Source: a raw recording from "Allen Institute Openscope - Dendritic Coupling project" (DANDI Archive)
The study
Awake head-fixed mice, free to run on a wheel, watch Gabor-patch sequences and natural movies, first regular, then with violated patterns in later sessions. A two-photon mesoscope records two depths at once, to ask whether coupling between apical dendrites and somata depends on how well visual input matches predictions.

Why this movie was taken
One of many recordings in the collection, from a session without violations; not chosen for what it shows, so it may be uneventful. Female mouse 655042 (Cux2-CreERT2;Camk2a-tTA;Ai93, 98 days), posteromedial visual area, GCaMP6f in layer 2/3 pyramidal neurons (brighter when calcium rises). Left: nominal 50 um, aimed at apical dendrites (may include upper somata). Right: nominal 150 um, aimed at cell bodies. Bright cells can ghost at the same spot in the other panel. Blank screen 0 to 9.9 s, then Gabor sequences to 50.3 s (four 0.3 s images, 0.3 s blank, every 1.5 s). She runs throughout (2.5 s means 7 to 33 cm/s). Motion-corrected and denoised by the authors; 3 raw frames averaged per frame (about 0.31 s), which blurs single image timing. Contrast fixed, set separately per panel; orientation may be altered; scale not recorded.

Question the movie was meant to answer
Does activity in either plane change between blank screen and regular Gabor sequences, or with running, and how do the two depths compare?

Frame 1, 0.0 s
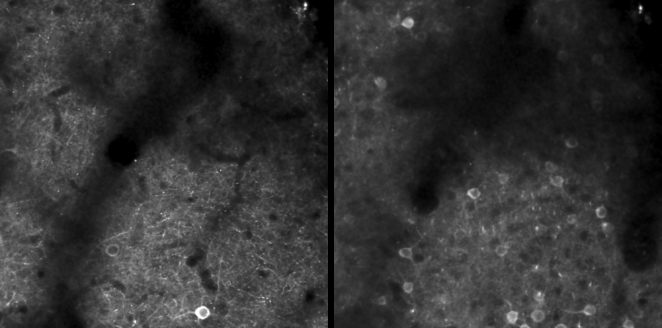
Layer 2/3 pyramidal neurons of posteromedial visual cortex are sampled here at two levels of their input-output path. Their somata and basal dendrites collect mainly feedforward and local input, while their apical tufts near the pia also receive feedback that, in predictive-processing models, carries expectations. Spikes, backpropagating action potentials and local dendritic events all admit calcium, which GCaMP6f reports, so brightness alone cannot say which occurred. The experiment asks whether regular Gabor sequences, or running, shift activity at either depth, and whether the two shift together.

The animal is now running before a blank screen, so any activity would be spontaneous or related to behavioural state. The shallow plane is a dense mesh of fine processes and bright puncta, probably largely apical dendrites, plus a few somata. The deeper plane holds scattered somata, many ringed because the indicator is mostly kept out of the nucleus. The brightest shallow soma has a counterpart at the matching deep position, so one may be a ghost. Blood vessels absorb and scatter light, leaving dark trunks and shadowing tissue below, where dimness does not mean silence. One frame cannot separate active cells from strongly expressing ones; this is the reference for later changes.

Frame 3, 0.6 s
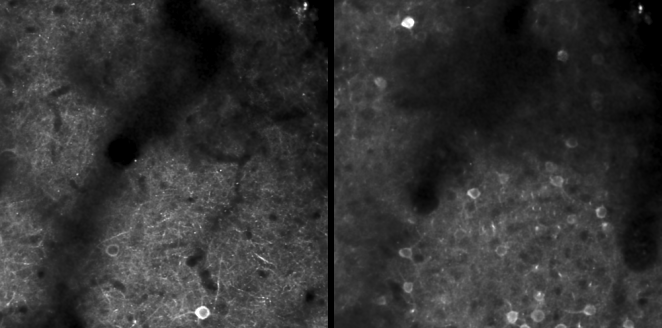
A sparse few neurons fire during the blank screen, so this spontaneous activity needs no visual pattern to drive it. In the deeper plane, an already bright soma near the edge of the large shadowed region jumps in GCaMP6f signal, and a second soma within the shadow goes from barely visible to distinct. Both are brighter at 0.6 s after little change at 0.3 s; such a fast onset fits calcium entering through voltage-gated channels during a short burst of spikes. Most other somata hold steady and the deep neuropil gains only 2 to 3%, which argues against a large shared rise.

In the shallow plane, a short oblique process and a longer thin one near the brightest soma light up over the same interval. A short process among the deep somata rises with them, from 0.3 s, although it lies well to one side. These are probably dendrites carrying backpropagating spikes or local events, and could belong to one arbor crossing both planes, but a single coincidence cannot show that. A reticulated strip in the dim tissue beside the large vessel also brightens briefly. It follows a vessel-like course, so eased shadowing is as likely there as dendritic calcium.

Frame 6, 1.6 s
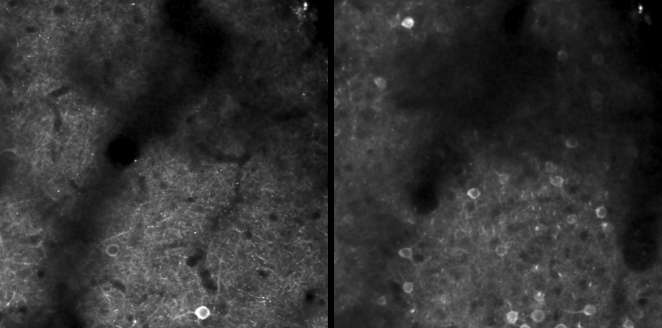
The two deep neurons that fired are now recovering, with no sign that their activity recruited their neighbours. The soma within the vascular shadow has already dimmed by 0.9 s and is faint again by 1.6 s. The bright soma at the shadow's edge holds its high GCaMP6f signal through 0.9 s, then falls. Its longer plateau could mean further spikes, or simply a larger calcium load or a signal near the display limit. Pumps and exchangers probably clear the calcium, and the indicator's own unbinding adds delay, so the decline outlasts the spiking.

In the shallow plane, the short oblique process and the long thin one also fade by 1.3 s. This return supports brief calcium transients rather than fixed differences in expression, but similar decay does not link these processes to the deep cells. The remaining somata and mesh stay nearly steady, so ongoing running produces no obvious population-wide rise at either depth.

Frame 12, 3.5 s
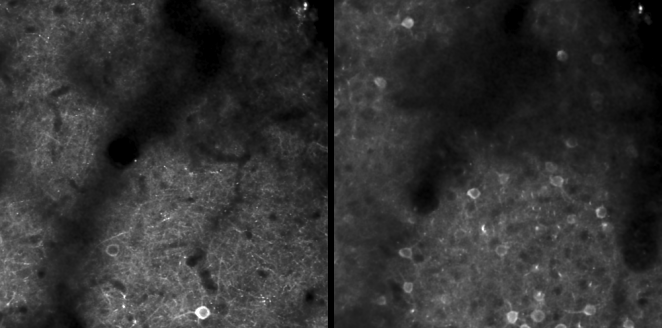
Spontaneous activity continues under the blank screen, in small, separate groups of shallow processes as well as in single deep neurons. In the deeper plane, a short process among the somata brightens from 3.2 s and peaks at 3.5 s. A few short shallow segments, clustered together but displaced to one side, rise with it, so both could be parts of one neuron's arbor; one coincidence is weak evidence. A soma in the vascular shadow climbs from 3.2 s and is distinct at 3.5 s, probably after a burst. The earlier bright soma keeps fading.

A branched-looking patch in the dim tissue near the far edge brightens from 2.8 to 3.5 s, mostly at 3.2 s, together with the shadowed soma. It could be one neuron's apical tuft, filled by backpropagating spikes or a dendritic spike. However, it keeps within a narrow dim band leading from the large vessel, the rest of that band lifts faintly, and the deep tissue at the matching place brightens by about a fifth. A brief easing of vascular shadow is therefore equally possible.

A few puncta light elsewhere by 3.5 s, while the tight cluster beyond the brightest soma, bright from the start, barely changes and may simply express strongly. Most somata stay steady, arguing against a uniform running-related rise.

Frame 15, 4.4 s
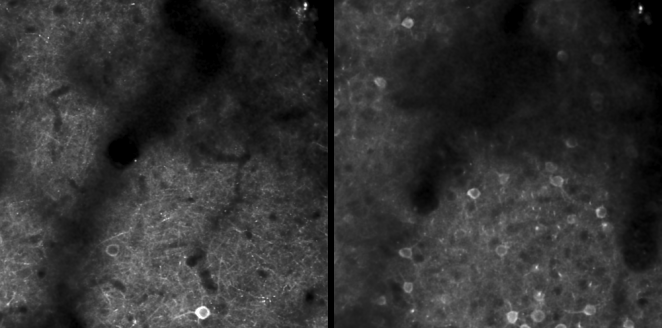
The active neurons and processes recover over this interval. In the deeper plane, the short process among the somata dims sharply by 3.8 s, and the shallow segments that rose with it fade on the same schedule. The soma in the vascular shadow stays distinct until 3.8 s but is faint at 4.1 s. In the shallow plane, the patch in the dim band also holds through 3.8 s and drops at 4.1 s, all its parts together. One neuron's tuft would behave this way, but so would returning vascular shadow, so the shared fall does not separate them.

The patch and the shadowed soma rise and fall together but lie far apart laterally, and GCaMP6f decay alone could give similar timing, so this does not show coupling. The cluster of puncta beyond the brightest soma stays as it was, which fits strong expression or continuing activity. A thin shallow process nearby stands out more by 4.4 s. Most other somata remain steady, so no plane-wide change marks this stretch of running.

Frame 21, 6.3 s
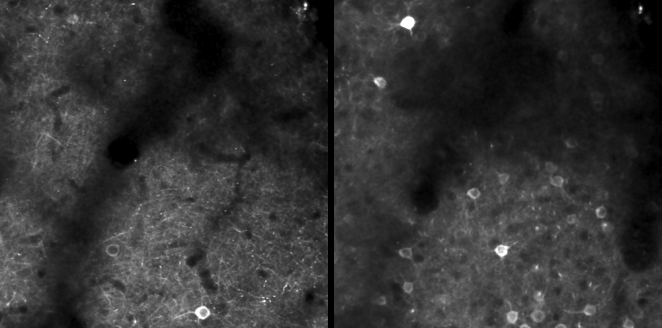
Several neurons now fire close together at both depths, still under a blank screen, in the broadest event so far. In the deeper plane, the soma that burst at 0.6 s brightens at 5.7 s and reaches the display limit by 6.0 s with its proximal dendrites outlined, probably because a sustained burst loads soma and dendrites with calcium. A faint soma beside it and a process near the lower somata rise at the same time. A ringed soma in the bright neuropil climbs modestly from 5.7 s, then jumps at 6.3 s, when another soma at the shadow's edge also brightens. Onsets spread over 0.6 s suggest a loose ensemble or shared input rather than one synchronous signal, and most other somata stay out of it.

In the shallow plane, a branching process lights at 5.7 to 6.0 s and is fading by 6.3 s, its branches together, so it is probably one apical dendrite. Several smaller segments rise with it. Its timing matches the faint deep soma closely, so that cell is a candidate parent, though nothing traces them together. A round patch appearing near the strongest soma's matching shallow position is probably its ghost.

Mean running speed is at its lowest here, about 7 cm/s, so slowing could favour this event.

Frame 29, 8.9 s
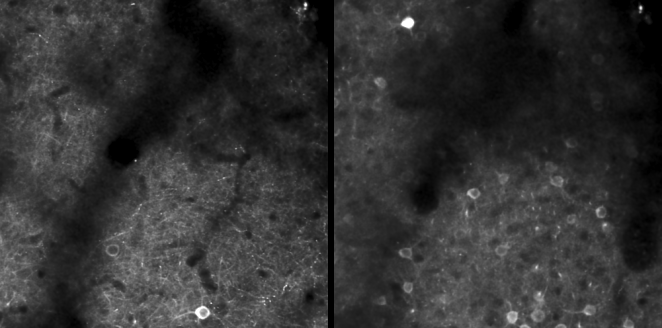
The deep neurons that fired together loosely are now clearing their calcium, still under the blank screen. The soma within the bright neuropil has lost most of its GCaMP6f signal by 7.3 s and shows only a dim ring by 7.9 s, which fits a brief burst followed by extrusion. The soma at the shadow's edge also dims by 7.3 s. The strongest neuron stays at the display limit, but its outlined dendrites fade. The round patch at its matching shallow position is clear at 7.3 s and much weaker by 8.9 s; if that is a ghost, it suggests this soma is recovering too, hidden by saturation.

A separate event follows at about 8.2 s, when a branched process just beside a deep ringed soma flares and fades within a second. That soma hardly changes, so this is probably a dendrite of another cell or a local event.

In the shallow plane, the branching process fades by 7.3 s. A beaded process near the persistent puncta cluster rises from 6.3 s, peaks near 7.0 s and holds a lower plateau, and the cluster itself brightens briefly near 8.2 s. These could be spiny dendrites or axons. Most other somata hold steady, so running brings no visible population-wide rise.

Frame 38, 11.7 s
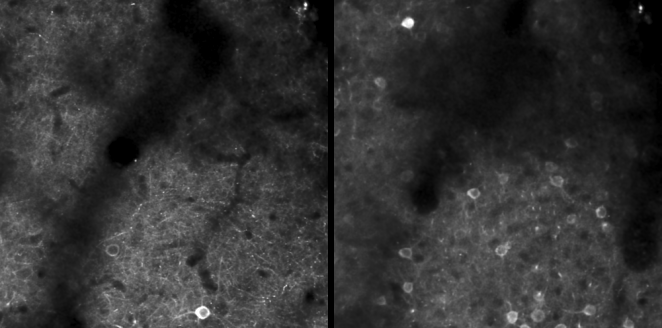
The cortex now receives regular Gabor sequences, from 9.9 s, and one deep neuron starts a train of activity almost at once, while neither plane shows a shared onset response. The faint soma beside the round vessel shadow, near baseline for most of the blank screen, rises from 10.4 s, peaks at 10.7 s and settles by 11.1 s onto a plateau that stays above its earlier level. Onset within about a second of the first sequence makes a visual response plausible, although a slow creep upward from about 9 s means it could have begun on its own. A ringed soma in the bright neuropil rises by 11.4 s and is brighter still at 11.7 s, but it also fired under the blank screen.

The strongest deep neuron probably fires again at 10.7 s: its dendrites regain their outline and the round patch at its matching shallow position reappears, which strengthens the ghost reading. Its soma dims by 11.7 s.

In the shallow plane, a small branched process near the far edge lights at 10.7 s, peaks around 11.4 s and starts to fade, probably a dendritic segment. The beaded process and its neighbouring puncta are weaker by 11.7 s, so their signal was partly activity, not just high expression.

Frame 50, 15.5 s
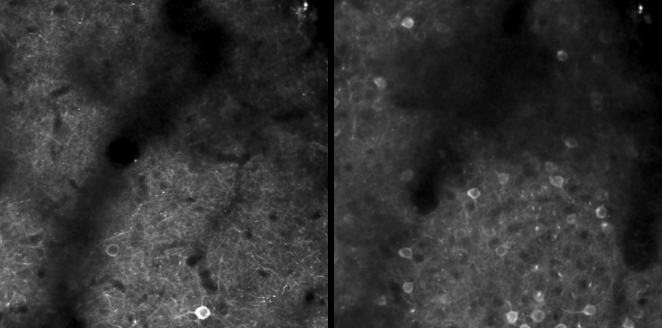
One deep neuron keeps firing at nearly the pace of the Gabor sequences, while the rest of both planes stays sparse. The soma beside the round vessel shadow peaks again at 12.3, 13.6 and 15.2 s, each time falling back onto a raised plateau within about 0.3 to 0.6 s. With the 10.7 s peak, these four fall 0.7 to 0.9 s after the start of successive sequences. That timing would suit a response to one of the later images, though frame averaging and indicator delay prevent naming it.

Other cells do not follow. The ringed soma in the bright neuropil loses its GCaMP6f rise by 12.3 s and does not regain it. The strongest neuron drops out of saturation and is a moderate ring by 15.5 s, as calcium is cleared. A soma in the vascular shadow appears at 13.0 to 13.6 s, fades, then is distinct again at 15.5 s, probably two bursts.

A short process among the deep somata flares at 13.6 to 13.9 s, and the same displaced shallow segments that rose with it at 3.5 s rise again. This repeat strengthens the case for one arbor crossing both planes, its soma unseen. The shallow pair of processes near the brightest soma also shows a small shared rise at 12.6 to 13.0 s.

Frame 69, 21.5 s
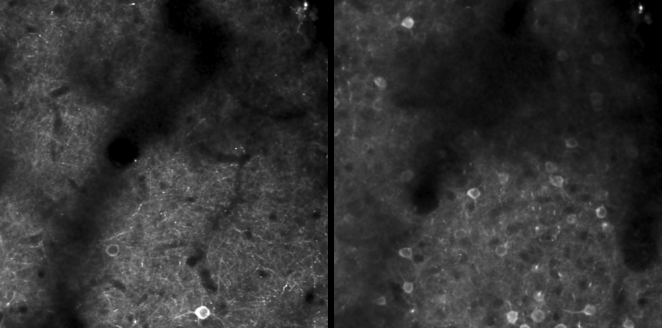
The Gabor sequences continue, and the deep neuron beside the round vessel shadow keeps firing but its rhythm loosens. It peaks at 16.8 s, on schedule, then only weakly near 19.0 s and again strongly at 20.2 s, later in the sequence than before. A visual drive that skips or shifts is possible; so is a rhythm of its own. The soma in the vascular shadow loses most of its GCaMP6f signal by 16.4 s, shows a weaker second rise near 19.6 s and is faint again at 21.5 s, as after brief bursts. Most other somata stay steady, so several further sequences have not recruited the population.

In the shallow plane, the brightest soma probably fires near 17.4 s: its rim is saturated, but its dim centre brightens and falls back, and the faint soma at the matching deep position rises slightly with it, as a ghost would. The beaded process near the puncta cluster rebuilds slowly from about 16 to 20 s, while the cluster itself stays weak. Puncta beside the fork of a small vessel build from about 18.3 s to 21.5 s, and a beaded process near the far edge stands out at 21.5 s; these are probably spiny dendrites or boutons.

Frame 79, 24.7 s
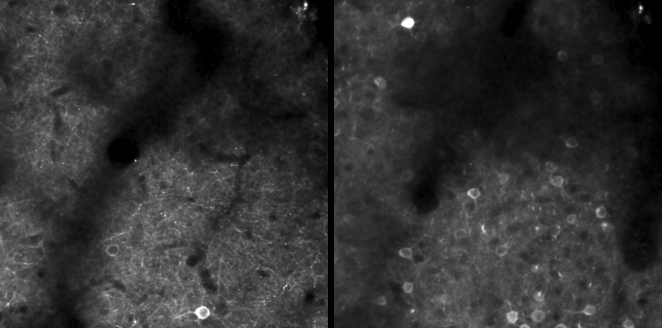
A large vascular change now begins alongside the neuronal activity. From about 21.5 s a curving band that branches from the large dark vessel darkens in the shallow plane, to roughly 60% of its earlier level by 24.3 s, and a blurred band below it darkens by about a third. Surrounding tissue stays stable, so a superficial vessel is probably widening and absorbing more light, not neurons falling silent. Cells beneath it, including parts of the vascular shadow and far edge, can no longer be read from brightness alone.

The strongest deep neuron fires again, about 12 s after its last visible burst: it jumps by 22.8 s and is at the display limit with its proximal dendrites outlined by 23.7 s. The round patch at its matching shallow position returns at 23.7 s, again fitting a ghost. This neuron also burst under the blank screen and stayed quiet through many sequences, so the patterns are neither necessary nor reliably sufficient to drive it. The soma beside the round vessel shadow keeps firing, at 21.8 and 23.4 s, near the sequence boundaries. A soma in the vascular shadow is active from 23.1 to 23.7 s.

The short process among the deep somata lights at 24.7 s with its displaced shallow partners, their third shared event.

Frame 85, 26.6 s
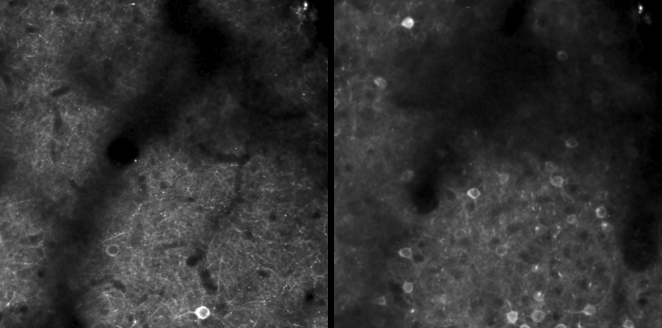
The superficial vessel keeps darkening the tissue under it, to about 40% of its earlier level in the shallow plane and half in the deeper one by 26.2 s, which fits continuing dilation. In other work, pial arterioles dilate when mice run [PMC7556878], and mean running speed rises here to about 31 cm/s, but the darkening began before that rise, so running alone may not have started it.

The strongest deep neuron is recovering while the Gabor sequences continue, with one interruption. Its GCaMP6f signal sags at 25.6 s, recovers at 25.9 to 26.2 s, probably with further spikes, and is clearly dimmer by 26.6 s as pumps clear a large calcium load. The short deep process loses nearly all its signal by 25.3 s, and its shallow partners fade too. Thin processes have more membrane per volume and can clear calcium faster than somata.

The soma beside the round vessel shadow holds its raised plateau without a distinct burst until about 26.6 s, about 3.2 s after the last, so it skips sequences. In the shallow plane, a short branched process toward the far edge lights by 25.0 s and fades by 26.2 s, without an evident deep partner.

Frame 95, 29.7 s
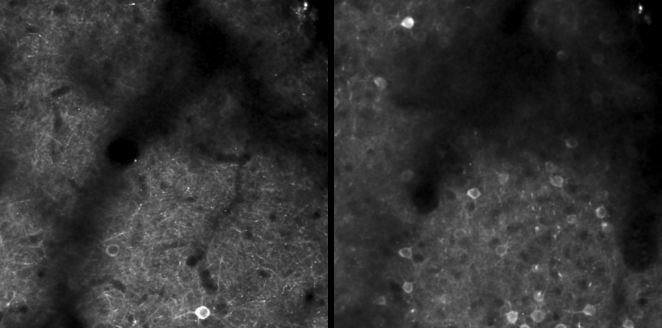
The vascular shadow reaches nearly its full depth while neuronal activity stays sparse under the Gabor sequences. By about 29 s the band under the superficial vessel has fallen to roughly a quarter of its earlier level in the shallow plane and under 40% in the deeper one. Dimmer cells there, such as the soma in the vascular shadow, may be masked rather than quiet.

The soma beside the round vessel shadow lies outside that band. It loses its 26.6 s rise by about 28.1 s, brightens strongly at 28.8 s and has dimmed by 29.1 s, so its early near-regular pace has given way to irregular intervals of 2 to 3 s. A thin shallow process, displaced to one side, brightens at 28.8 s as it did during several earlier bursts, making it a candidate dendrite of this cell. A selective but unreliable visual response is possible, as is ongoing spontaneous firing.

The strongest deep neuron returns to a low at about 27.5 s, then makes two small rises, at 28.5 s and at 29.4 to 29.7 s, probably a few spikes each. In the shallow plane, a few puncta light at 28.8 s and are weaker by 29.7 s, probably a dendritic segment or boutons.

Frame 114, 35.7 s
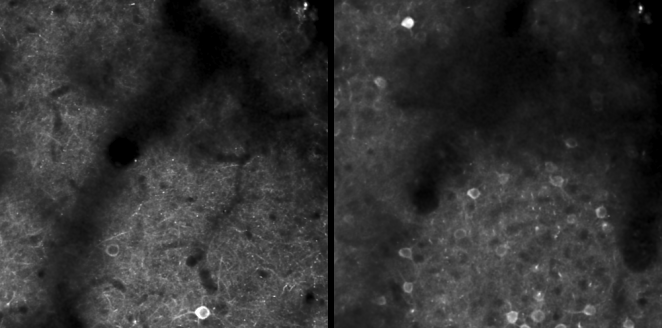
The ensemble seen under the blank screen at about 6 s fires again, now during the Gabor sequences. The strongest deep neuron brightens by 31.0 s, sags slightly at 31.9 s and bursts harder from 32.2 s with its proximal dendrites outlined. At 32.2 to 32.6 s the faint soma beside it, the ringed soma in the bright neuropil and several deep processes brighten too. In the shallow plane, the same branching process lights, together with many smaller segments. The active area at both depths rises several-fold, then fades over about two seconds. The soma at the shadow's edge, which joined at 6.3 s, does not. The faint deep soma and the branching shallow process have now risen together twice, which makes them candidate parts of one neuron, though shared input would look the same.

Mean running speed falls to about 16 cm/s here, and the 6 s event also came as she slowed. Two events cannot establish a link, but they argue against the Gabors as the trigger.

The soma beside the round vessel shadow peaks last at 30.0 s and decays to baseline by about 33 s, although the sequences continue. The round patch at the strongest neuron's matching position follows its burst again, as a ghost would. A short shallow process flares at 33.8 s, and a faint patch within the vascular band only at 35.7 s.

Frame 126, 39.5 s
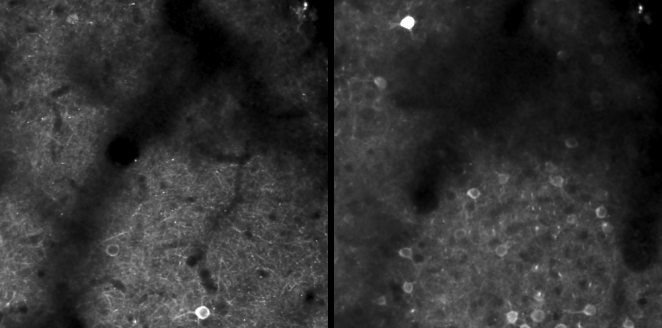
The strongest deep neuron clears most of its calcium, then bursts again about 8 s after its previous onset, this time without the ensemble that fired at 32 s. Its GCaMP6f signal declines to a low at about 38.3 s, jumps by 38.9 s, and is at the display limit by 39.2 s, with its proximal dendrites outlined at 39.5 s. This fall and fast rise fit a fresh volley of spikes rather than slow drift. The round patch at its matching shallow position returns by 39.2 s, again consistent with a ghost.

A soma in the vascular shadow probably fires two short bursts, at 36.4 s and again at 38.9 s after a slow rise from 38.3 s, readable even though the vessel above still darkens that region. Its first burst has no partner in the strong neuron, so shared drive is not established.

In the shallow plane, several rows of puncta far from the shadow light from about 38.0 s, peak near 38.6 s and weaken by 39.5 s, just before the strong neuron's jump. They are probably boutons on axons or spines on dendrites; starting first, they are not driven by that neuron's burst. Most other somata hold steady.

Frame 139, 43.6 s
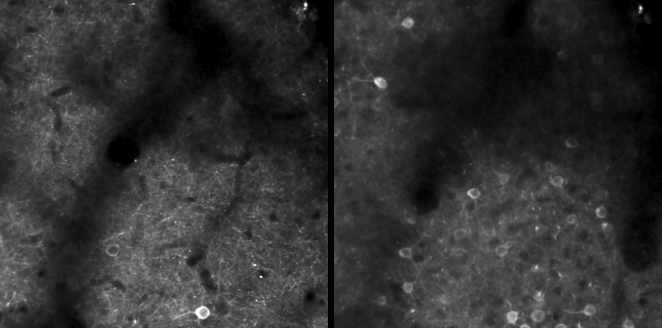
A second deep neuron, the soma at the shadow's edge on the same side as the strongest cell, now fires at least twice while the strongest one recovers. Its GCaMP6f signal changes little until 40.5 s, jumps at 40.8 s with two proximal dendrites outlined, drops by 41.7 s, then rises again at 43.0 to 43.6 s. Soma and dendrites brighten together, probably because backpropagating spikes admit calcium into both; the second rise suggests further spiking.

A ringed soma in the bright neuropil flares slightly earlier, from 40.5 s, but it is back near baseline by 41.7 s and does not join the second rise. These two also jumped together at 6.3 s, so occasional shared input is possible, yet the ringed soma has fired without its partner at 11.7 and 32.6 s. The strongest neuron leaves saturation and dims to a moderate ring by 42.4 s, as calcium clears.

In the shallow plane, several puncta flare at 40.8 to 41.1 s and are mostly gone by 42.4 s, and a separate pair lights only at 43.3 to 43.6 s, probably spines or boutons. Neither group has a traceable deep partner, and most somata stay steady as the Gabor sequences continue.

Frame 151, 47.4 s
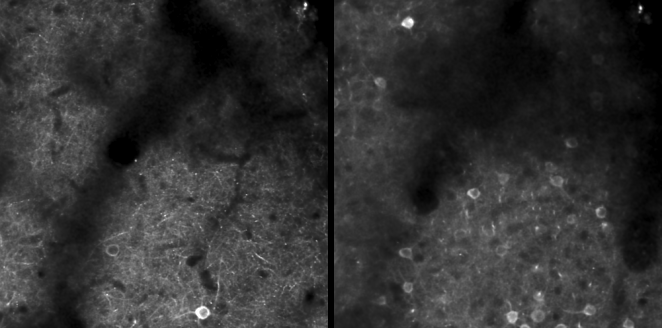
The deep neuron at the shadow's edge that began firing at 40.8 s escalates to its strongest burst so far, then falls quiet, still during the Gabor sequences. After a peak near 43.9 s its GCaMP6f signal drops, reaches the display limit at 45.5 s with both proximal dendrites brighter, and is back to baseline by 46.8 s. Soma and dendrites rise and fall together, as backpropagating spikes followed by calcium extrusion would produce. A short shallow segment displaced from the soma follows its peaks and may be one of its dendrites. The strongest neuron is active again alongside it, rising from 44.3 s, peaking near 45.2 s, dimming by 46.2 s and up again by 47.4 s, so the two overlap but do not share one time course.

A short process in the deep neuropil flares at 46.8 s with its displaced shallow segments, their fourth shared event. By 47.4 s the shallow pair near the brightest soma begins to brighten, along with other segments radiating around it and the second short deep process, all of which recall the event at 0.6 s. The same sets keep recurring and the images stay aligned, so these are probably dendritic events rather than a change of focus.

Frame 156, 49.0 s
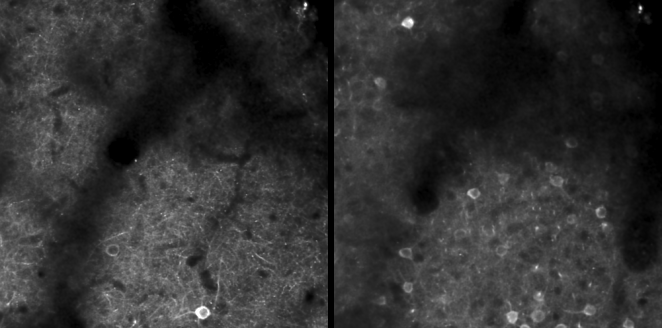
A shallow dendritic set and the strongest deep neuron are both active, each on its own timing, while most somata stay near baseline. The strongest neuron, already raised at 47.4 s, gains GCaMP6f signal by 48.1 s, reaches the display limit at 48.4 s and is clearly dimmer by 49.0 s, so this burst is briefer than its earlier ones. The other neuron at that edge, which burst at 45.5 s, stays quiet.

In the shallow plane, the short oblique process and the thin one beside the brightest soma peak at 47.7 s, dip at 48.1 s, partly recover at 48.4 s and then fade. Several further segments scattered around them rise and fall on the same schedule, as does a short process among the deep somata well to one side. The two bright segments are thus probably parts of a larger apical arbor, and the deep process may be its trunk or an oblique branch. Shared input to several cells remains possible. The set's first peak precedes the strongest neuron's, and that neuron has burst many times without it, so its spikes do not drive these dendrites.

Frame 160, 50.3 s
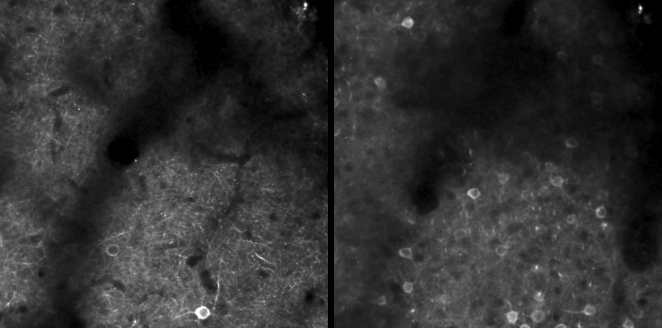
The shallow dendritic set near the brightest soma activates again after the strongest deep neuron's burst has subsided. Its two brightest processes dim through 49.6 s, begin to recover at 50.0 s and are clearly brighter by 50.3 s, while vessel outlines and most of the mesh stay stable. With rises at 0.6, 12.6, 47.7 and 48.4 s, this repeat strengthens the reading of one apical arbor, or of processes with common input. The adjacent bright soma is saturated at its rim, but its dim centre stays flat, so it probably does not burst with them. The strongest deep neuron has been losing GCaMP6f signal since 48.7 s, which also argues against its being the source.

Across the movie, activity is mostly sparse at both depths, broken by an ensemble that fires near 6 and 32 s, once under the blank screen and once under Gabors. One deep neuron fires at close to the sequence pace from 10.7 s and then stops near 30 s, but the population shows no shift at Gabor onset. Both ensemble events fall when she slows, yet she never rests, so running is only hinted at. Several deep and shallow processes recur together, which suggests coupling without tracing it.

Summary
Layer 2/3 pyramidal neurons integrate feedforward and local input near their somata and, in predictive-processing models, feedback on their apical tufts; spikes and dendritic events admit calcium, which GCaMP6f reports. Here both depths show mostly sparse activity that turns over among individual cells and processes. A loose ensemble of deep somata and shallow processes fires at 5.7 to 6.3 s under the blank screen and again at 32.2 to 32.6 s during Gabors. The strongest deep neuron bursts repeatedly, at 0.6, 6.0, 10.7, 22.8, 31 to 33, 38.9, 45.2 and 48.4 s, dimming over seconds as calcium clears, while a neighbour at the shadow's edge bursts at 6.3 s and between 40.8 and 45.5 s. One deep soma beside a round vessel fires in a train from 10.7 to 30.0 s. From about 21.5 to 31 s a superficial vessel, probably dilating, cuts the signal beneath it to about a quarter in the shallow plane and a third in the deeper one, and it stays dark to the end. Most somata and the surrounding mesh stay near their starting level.

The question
The movie answers partly. Neither depth shifts as a population at Gabor onset, and neither plane's mean follows the sequence cycle. The exception is the soma beside the round vessel: near baseline before 9.9 s, it peaks at 10.7, 12.3, 13.6, 15.2 and 16.8 s, each 0.7 to 0.9 s into a sequence. Its timing then drifts and it stops near 30 s, so a visual response is plausible but not established. For running, activity in the deeper plane was lower when mean speed was higher and both ensemble events fell as she slowed. The shallow plane showed little such relation, and neither held in a faster-running clip from the same mouse, so this is only a hint. Running effects are known to vary in sign across extrastriate areas [PMC8967903]. Both depths share the ensemble events; otherwise deep bursts can fill a soma for seconds, whereas shallow events are usually brief and local. No dendrite was traced to its soma, but some deep and shallow structures rise together repeatedly.

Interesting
First, a short deep process and a cluster of shallow segments displaced from it brighten together four times (3.5, 13.8, 24.7 and 46.8 s). They may be one neuron's arbor crossing both planes. The co-activation is clear and is not a same-spot ghost; the anatomy is a guess. A structural stack between the planes would decide.

Second, the two shallow processes beside the brightest soma rise at 0.6, 12.6, 47.7, 48.4 and 50.3 s, joined in the larger events by other segments around them and, at 0.6 and 47.7 s, a deep process. This looks like one apical arbor, with moderate confidence; shared input is the alternative. The brightest soma does not appear to fire with them. Sparse labelling would help.

Third, the superficial vessel's shadow could be mistaken for falling neuronal activity, and branched-looking patches within its band near 0.6, 3.5 and 47.4 s could be tufts or brief changes in shadowing. Pial arterioles are known to dilate with locomotion [PMC7556878], but this darkening began before mean speed rose. Imaging a vessel dye with pupil and fast running traces would separate the causes.

